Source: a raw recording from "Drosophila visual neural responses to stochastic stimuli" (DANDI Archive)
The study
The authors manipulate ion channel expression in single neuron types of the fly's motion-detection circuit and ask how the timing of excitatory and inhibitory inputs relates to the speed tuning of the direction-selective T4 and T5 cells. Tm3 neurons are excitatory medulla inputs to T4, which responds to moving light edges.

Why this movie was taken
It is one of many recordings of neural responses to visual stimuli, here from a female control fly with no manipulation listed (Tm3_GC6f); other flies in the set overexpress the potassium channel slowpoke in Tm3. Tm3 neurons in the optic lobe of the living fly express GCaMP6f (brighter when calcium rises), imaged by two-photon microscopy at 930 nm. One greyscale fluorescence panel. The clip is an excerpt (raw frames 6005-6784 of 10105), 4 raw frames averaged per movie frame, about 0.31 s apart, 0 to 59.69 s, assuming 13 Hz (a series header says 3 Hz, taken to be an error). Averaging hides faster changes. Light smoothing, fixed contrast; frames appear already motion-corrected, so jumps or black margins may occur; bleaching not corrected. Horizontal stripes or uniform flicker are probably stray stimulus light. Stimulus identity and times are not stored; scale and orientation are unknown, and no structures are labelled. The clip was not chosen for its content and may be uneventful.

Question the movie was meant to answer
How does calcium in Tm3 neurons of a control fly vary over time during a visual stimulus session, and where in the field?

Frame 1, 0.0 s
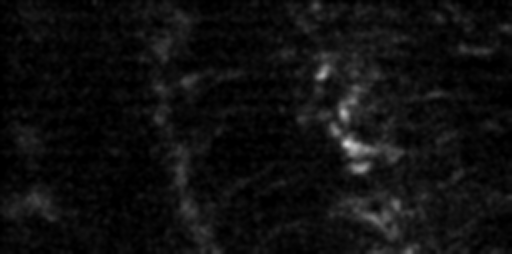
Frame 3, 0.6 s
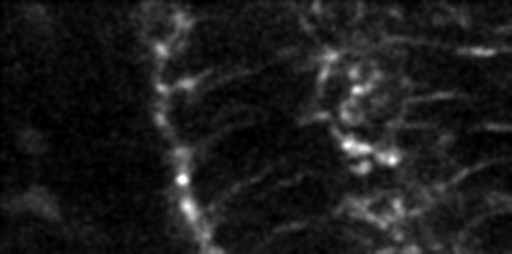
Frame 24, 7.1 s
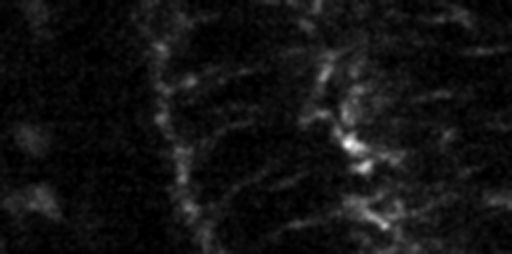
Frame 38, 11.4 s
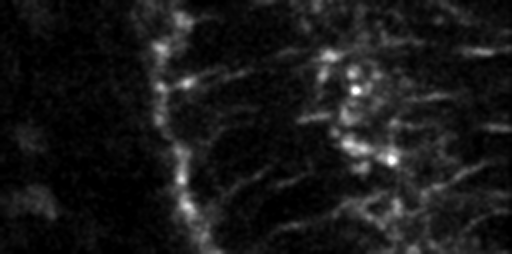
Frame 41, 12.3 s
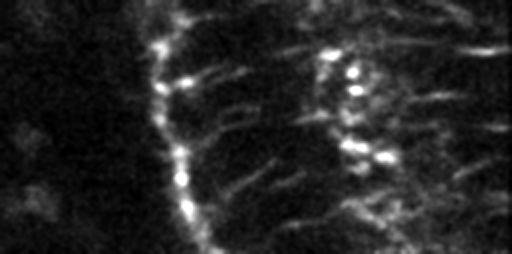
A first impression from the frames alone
A Tm3 site that ignores the 10 s cycle but appears to follow the fast fluctuations in both directions around a high resting level. Seen in frames: the bend is nearly as bright in quiet phases as in active ones. Within active periods it climbs well above its resting level (12.3, 25.5, 44.3 s) and falls below or near it (23.7 s, also about 42.5 s). The band and swellings instead sit near dark at rest and mainly go up. Inference: a site with high resting calcium could signal increments and decrements almost linearly, so its mean would barely change while its variance rises; a low-calcium site would rectify and turn the same input into a plateau. This would be a release-relevant difference between arbors of one labelled cell type. The main competitor is a field-wide focus or brightness change that scales every site, with a calcium-insensitive bend. The notes treated the bend as steady and did not consider a variance change.

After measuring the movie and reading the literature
Steady bright Tm3-layer patch flickers during stimulation
In one fly, a patch that is bright at rest in an inner visual layer flickers more during stimulation, much of it in step with the display and the surrounding tissue, but its brightest parts do not fall below rest in dark frames, so a separate two-way signal there is not shown.

The tests that would settle this claim could not be run: there is no red marker, stimulus record or raw-rate data, and the same bend cannot be seen under a repeated stimulus.

Tm3 neurons excite T4 and have wide collaterals in M1 and M5. The clip shows an outer band and an inner, M5-like layer; layer names are inferred. About every 10 s the band and inner swellings rise about threefold, while one bent chain rises 4-25%. A low-modulation inner layer appears in 3 of 3 similarly oriented control movies.

The first reader proposed that this patch carries the fast stimulus in both directions around a high resting level, while the band rectifies. The high rest, the small step and the extra flicker are there: fast SD is larger in active phases in 6 of 6 epochs, with about fourfold variance. But cell bodies (2.7, 3.7), band (3.2) and background (8.5) also rise, although neighbouring chain sites rise less (1.5, 2.4). In the matching layer the rise is clear only in the other movie of this same fly, and negligible in two other flies.

Background is display-locked, r=0.95 between two flies over the same raw frames, and explains similar shares of bend, cell-body and band variance. Yet stray light added to the picture is too small, 17 raw units against more than 300, and uniform gain is unlikely. With a display trace from another fly, the steady layer follows it as well as the responders do, cell bodies less. A display-locked neuropil calcium signal is therefore the likeliest source (inferred), from this structure or neighbours. Mixing in proportion to the slow step predicts a third of the flicker.

Direction is mixed. In the darkest frames the bend cores sit at rest (0.99, 1.01), but the lower spot (0.88) and the layer mask (0.95; 0.93 in the fly's second movie) go slightly under; another fly does not (1.05). The mask was chosen for low modulation, which biases this. The band, called rectifying, also moves up and down around its plateau (2.30, 3.05). Bend-band coupling remains 0.45-0.59 after removing cell bodies and background and falls to 0.01-0.25 only when neighbouring steady sites are removed, possibly overcorrecting. A cross-fly residual is 0.43 one way, 0.19 the other.

Averaging, smoothing and clipping could shape part of this, and single-frame axial motion is possible. Verdict: a high-resting, weakly modulated layer is seen; a separate linear Tm3 compartment is not shown. PMC8371135 already gives the principle for OFF-pathway cells. The source paper could not be opened.

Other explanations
1. Two-way (near-linear) calcium at a high-resting Tm3 site: about 18%. For: layer mask 5-7% below rest in dark frames in both movies of this fly, lower spot 12%, more than additive light allows (background changes about 16 units; inference); other2 low-modulation pixels keep r=0.43 with other5 after removing responders, background and cell bodies. Against: the reverse removal gives 0.19, p=0.08; bend cores do not go under; other2, another fly, does not (1.05); the mask was chosen for a low active/quiet ratio, which favours values near or below rest; the band also moves up and down around its plateau (2.30 dark, 3.05 bright, in units of rest).
2. Off-target or different labelled cell type with high baseline: about 15%. Untestable without a marker.
3. Focus, motion or field gain: about 8%. In-plane shift is equal in active and quiet (0.63, 0.65 px); cross-fly locking argues against motion; uniform gain is unlikely since cell-body 42,203 scales 4-5 times less than the bend. Axial motion in single frames is not excluded.
4. Additive stray light alone: excluded; subtraction lowers low-modulation SD only from 132 to 121.

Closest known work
Nearest: PMC8371135 (opened). Tm9, Tm2 and CT1 show calcium decrements to ON stimuli when baseline calcium is raised; it says baseline fluorescence largely determines the dynamic range of detectable changes. Same: high baseline reveals decrements. Different: OFF-pathway cells, known stimuli. What would be left as new, if true, is a resting-level and fast/slow difference between arbors in a Tm3 line; this is not established here.
PMC6079023 (opened): Mi1 calcium falls below rest on hyperpolarisation; notes that regions of one neuron could differ in resting calcium. Different: Mi1, optogenetic drive.
PMC13211874 (opened): C2 and C3 response amplitude differs across medulla layers. Different cell types; no resting-level or variance analysis seen.
PMC5435463 (opened): Tm3 has wide collaterals in M1 and M5; anatomy only.
PMC7485980 (opened): no relevant Tm3 passage found.

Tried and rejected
Tests the claim needs that could not be run: red calcium-insensitive marker, stimulus sequence, unaveraged 13 Hz frames, same bend under a repeated stimulus. Main matched to other movies by response lag gave no unique alignment; only other5-other2, same raw range, is usable (responders r=0.64).
Also tried: saturation and site statistics; registration; static/active map fits, where the static coefficient is shared between regions in active phases (bend-lower 0.87, bend-soma 0.46); frame-ratio maps, where bend dips are field-wide and weaker to the right; subtracting additive background, little change.
Data handling: four-frame averaging and smoothing blur fast changes and mix neighbours, clipping cuts peaks, one optical plane cannot separate axial motion, and the 60 s excerpt holds six epochs. These could produce part of the fluctuation pattern but not the threefold difference in slow step. In a check the 'soma' masks of other4 and other6 are background masks and are not used.
Changed on review: novelty from 'artefact' to 'not real' (the separate two-way signal is not shown; an optical artefact is not shown either), and interpretation from 'not supported' to 'cannot tell'.

